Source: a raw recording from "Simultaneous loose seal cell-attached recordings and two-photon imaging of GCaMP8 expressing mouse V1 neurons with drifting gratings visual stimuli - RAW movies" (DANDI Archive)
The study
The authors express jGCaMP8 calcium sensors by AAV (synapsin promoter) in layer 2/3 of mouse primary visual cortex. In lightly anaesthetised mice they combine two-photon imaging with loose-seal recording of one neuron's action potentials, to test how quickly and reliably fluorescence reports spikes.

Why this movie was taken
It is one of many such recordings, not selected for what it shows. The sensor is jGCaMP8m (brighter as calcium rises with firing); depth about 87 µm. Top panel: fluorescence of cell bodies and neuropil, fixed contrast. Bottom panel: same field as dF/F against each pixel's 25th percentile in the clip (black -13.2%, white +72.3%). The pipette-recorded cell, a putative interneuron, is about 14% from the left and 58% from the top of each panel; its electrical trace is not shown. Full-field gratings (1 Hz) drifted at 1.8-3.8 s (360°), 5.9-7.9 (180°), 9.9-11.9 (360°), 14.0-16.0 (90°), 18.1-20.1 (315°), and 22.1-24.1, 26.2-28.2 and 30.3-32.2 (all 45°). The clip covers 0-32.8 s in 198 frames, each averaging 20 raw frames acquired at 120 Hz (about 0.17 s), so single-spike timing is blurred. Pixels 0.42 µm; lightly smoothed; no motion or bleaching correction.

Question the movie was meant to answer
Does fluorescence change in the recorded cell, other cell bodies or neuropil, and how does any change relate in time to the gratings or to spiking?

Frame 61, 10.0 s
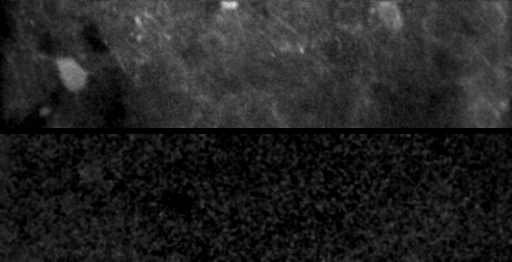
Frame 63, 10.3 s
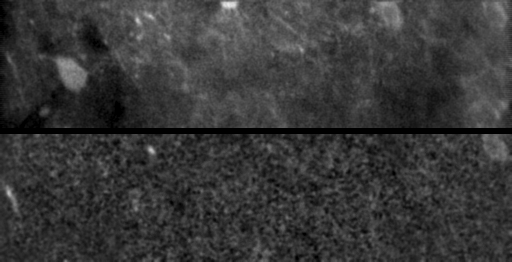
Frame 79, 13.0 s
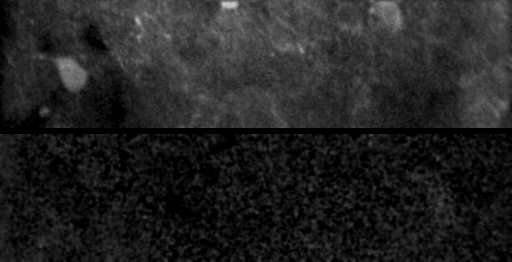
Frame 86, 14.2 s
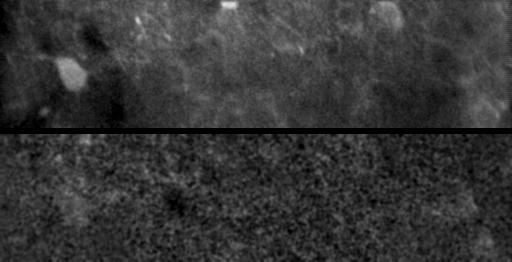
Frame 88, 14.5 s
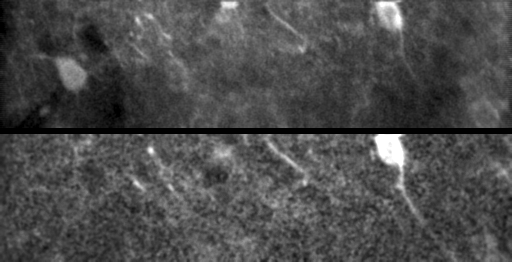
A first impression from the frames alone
Interneuron activity recurs in the grey interval before gratings, possibly an entrained or anticipatory rhythm. The recorded soma rises at 8.8-9.3, 13.8, 17.5-17.8, 21.3-22.0 and 28.7-29.8 s, each before the next onset (9.9, 14.0, 18.1, 22.1, 30.3 s), and the pipette counts support most of these rises. Other cells also become active shortly before onsets, near 13.8, 17.5, 22.0, 26.1 and 30.1 s. Onsets are almost strictly periodic, about 4.1 s apart. Inference: beyond suppression at onset, the network could be entrained by the regular schedule, or the interneuron could be released about 1-2 s after each offset. Rises late in gratings (23.8 and 27.3-27.5 s) count against a strict rule, and a spontaneous slow oscillation under anaesthesia could align by chance.

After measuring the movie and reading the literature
Interneuron bursts between gratings, no proven timing
One mouse visual-cortex interneuron fired strong bursts in the grey screen before five of eight gratings, but it also burst during two gratings and no test put the pattern clearly beyond chance, so anticipation of the next grating is not supported.

The tests that would decide this claim cannot be run here: the full-session spike train, jittered or omitted gratings, and a blank-screen recording. The source stimulus is a fixed 2-s grey followed by a 2-s grating, so time since the last grating and time to the next are the same variable. The tests that could be run do not support anticipation.

What is seen is a recorded interneuron that fires irregular bursts, in both calcium and electrode counts. Strong bursts fall in 5 of 8 greys and 2 of 8 gratings, which is not distinguishable from chance (5 of 17 grey bins against 2 of 16 grating bins, p=0.22). Firing in the last grey second beats the following grating in 5 of 8 cycles, with three consecutive cycles carrying most of the difference. The average lean, 9.9 against 7.0 spikes/s, has p=0.12. Calcium peaks are no commoner just before onsets than time alone predicts (6 of 22), and the 13.8 s rise peaks after onset.

Subtracting neuropil makes a pre-onset rise appear in the soma. The same subtraction makes one in a cell of another movie that fired a single spike, so this is no evidence of firing.

The network part fails more clearly. With fragments merged and motion frames dropped, 8 of 52 events from other cells fall in the last grey second against 11.8 expected. Neuropil is lower just before onsets than otherwise here and in 5 of 5 other movies.

Two results lean the other way. The only other interneuron also fires more before onsets than in the first grating second (p=0.06), giving pooled p=0.028 over 16 cycles from two cells. And a pyramidal cell in the same mouse fired 3 of 4 spike events in the last grey second (p=0.05; 3 of 6 events across pyramidal movies, p=0.17). I therefore withdraw any contrast between cell types, and a weak grey preference stays possible. Its cause, whether suppression and release or something else, is untested.

Averaging 20 frames cannot produce the electrical bursts. Excerpting 33 s of a longer session could produce an apparent rhythm.

I found no passage in the source paper on this. The nearest paper I opened, PMC12094227, describes visual-cortex units suppressed by images and active between them in awake mice. Nothing beyond it is established here.

Verdict: real bursts, no demonstrated timing. Chance alignment about 50%, release after gratings about 40%, anticipation about 4%.

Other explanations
1. Suppression by full-field gratings and release after offset, about 40%. For: 9.1 vs 7.0 spikes/s grey vs grating, same sign in the other interneuron, published precedents. Against: not significant in either cell alone; two of the strongest burst bins are inside 45-degree gratings; 3 of 8 cycles go the other way. Mechanism untested.
2. Entrained or anticipatory timing, about 4%. For: fixed 2 s + 2 s schedule; bursts at 13-14, 17-18 and 21-22 s are 4 s apart; the same-mouse pyramidal cell has 3 of 4 events just before onsets. Against: other cells show no pre-onset excess, field at trough, no 4 s spike peak, 3 of 8 greys lack a strong burst. Offset and onset times are inseparable here.
3. Analysis artefact as the whole account, about 4%. For: neuropil subtraction alone makes a pre-onset excess, even in a nearly silent cell. Against: electrical bursts are independent of it.
The small remainder is left for an unlisted cause.

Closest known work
NEAREST: PMC12094227 (passages opened): visual-cortex STIM-OFF clusters suppressed during images and active between them, one peaking at the next onset; no response timed to the omitted image; release from inhibition discussed. Same: possible higher firing between stimuli. Differs: awake task mice, many units. Left as new: nothing established.
PMC7043888 (passages opened): VIP cells ramp between familiar images and are suppressed at onset. Same shape as the claim; trained awake mice, identified cells.
PMC7591255 (passages opened): high-contrast full-field 1 Hz gratings suppress many VIP cells below baseline. Similar stimulus; our cell type is unknown.
PMC5747522 (passages opened): pigeon thalamic cells keep a rhythm after light/dark cycles under ketamine-xylazine; cycles of 5 s/5 s or shorter did not induce it. Nearest to entrainment; different species, area and period.
PMC12369306 (passages opened): optogenetic rebound spiking in anaesthetised V1; related only through release.

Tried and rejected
Withdrawn from my first draft: that pyramidal cells lack the effect. That rested on raw fluorescence while the interneurons were judged on spikes; the matched tests do not support a cell-type difference. Also withdrawn: neuropil-corrected soma excess as support.
Results favouring the claim: corrected soma p=0.003 against phase-randomised and 0.025 against shift and rotation nulls; its spectrum peaks at 4.06 s, but so does the subtracted neuropil; second interneuron circular shift p=0.006. Shifts within a periodic stimulus are not independent (about 24 frames or 4 one-second bins per cycle), so these p-values are optimistic; phase-randomised spike p=0.06. Dropping one cycle leaves pre minus grating between +1.6 and +3.8/s, so the sign is stable.
Projection and averaging: 20-frame averaging (0.17 s) and light smoothing cannot create 4 s timing or the electrical bursts. Spike counts came in 1 s bins apportioned to windows, which blurs timing and can move spikes across an onset. The 32.8 s clip is about 20% of the raw frames, so excerpting could make or hide an apparent rhythm.
Not runnable: full-session spikes, jittered or omitted gratings, blank screen.

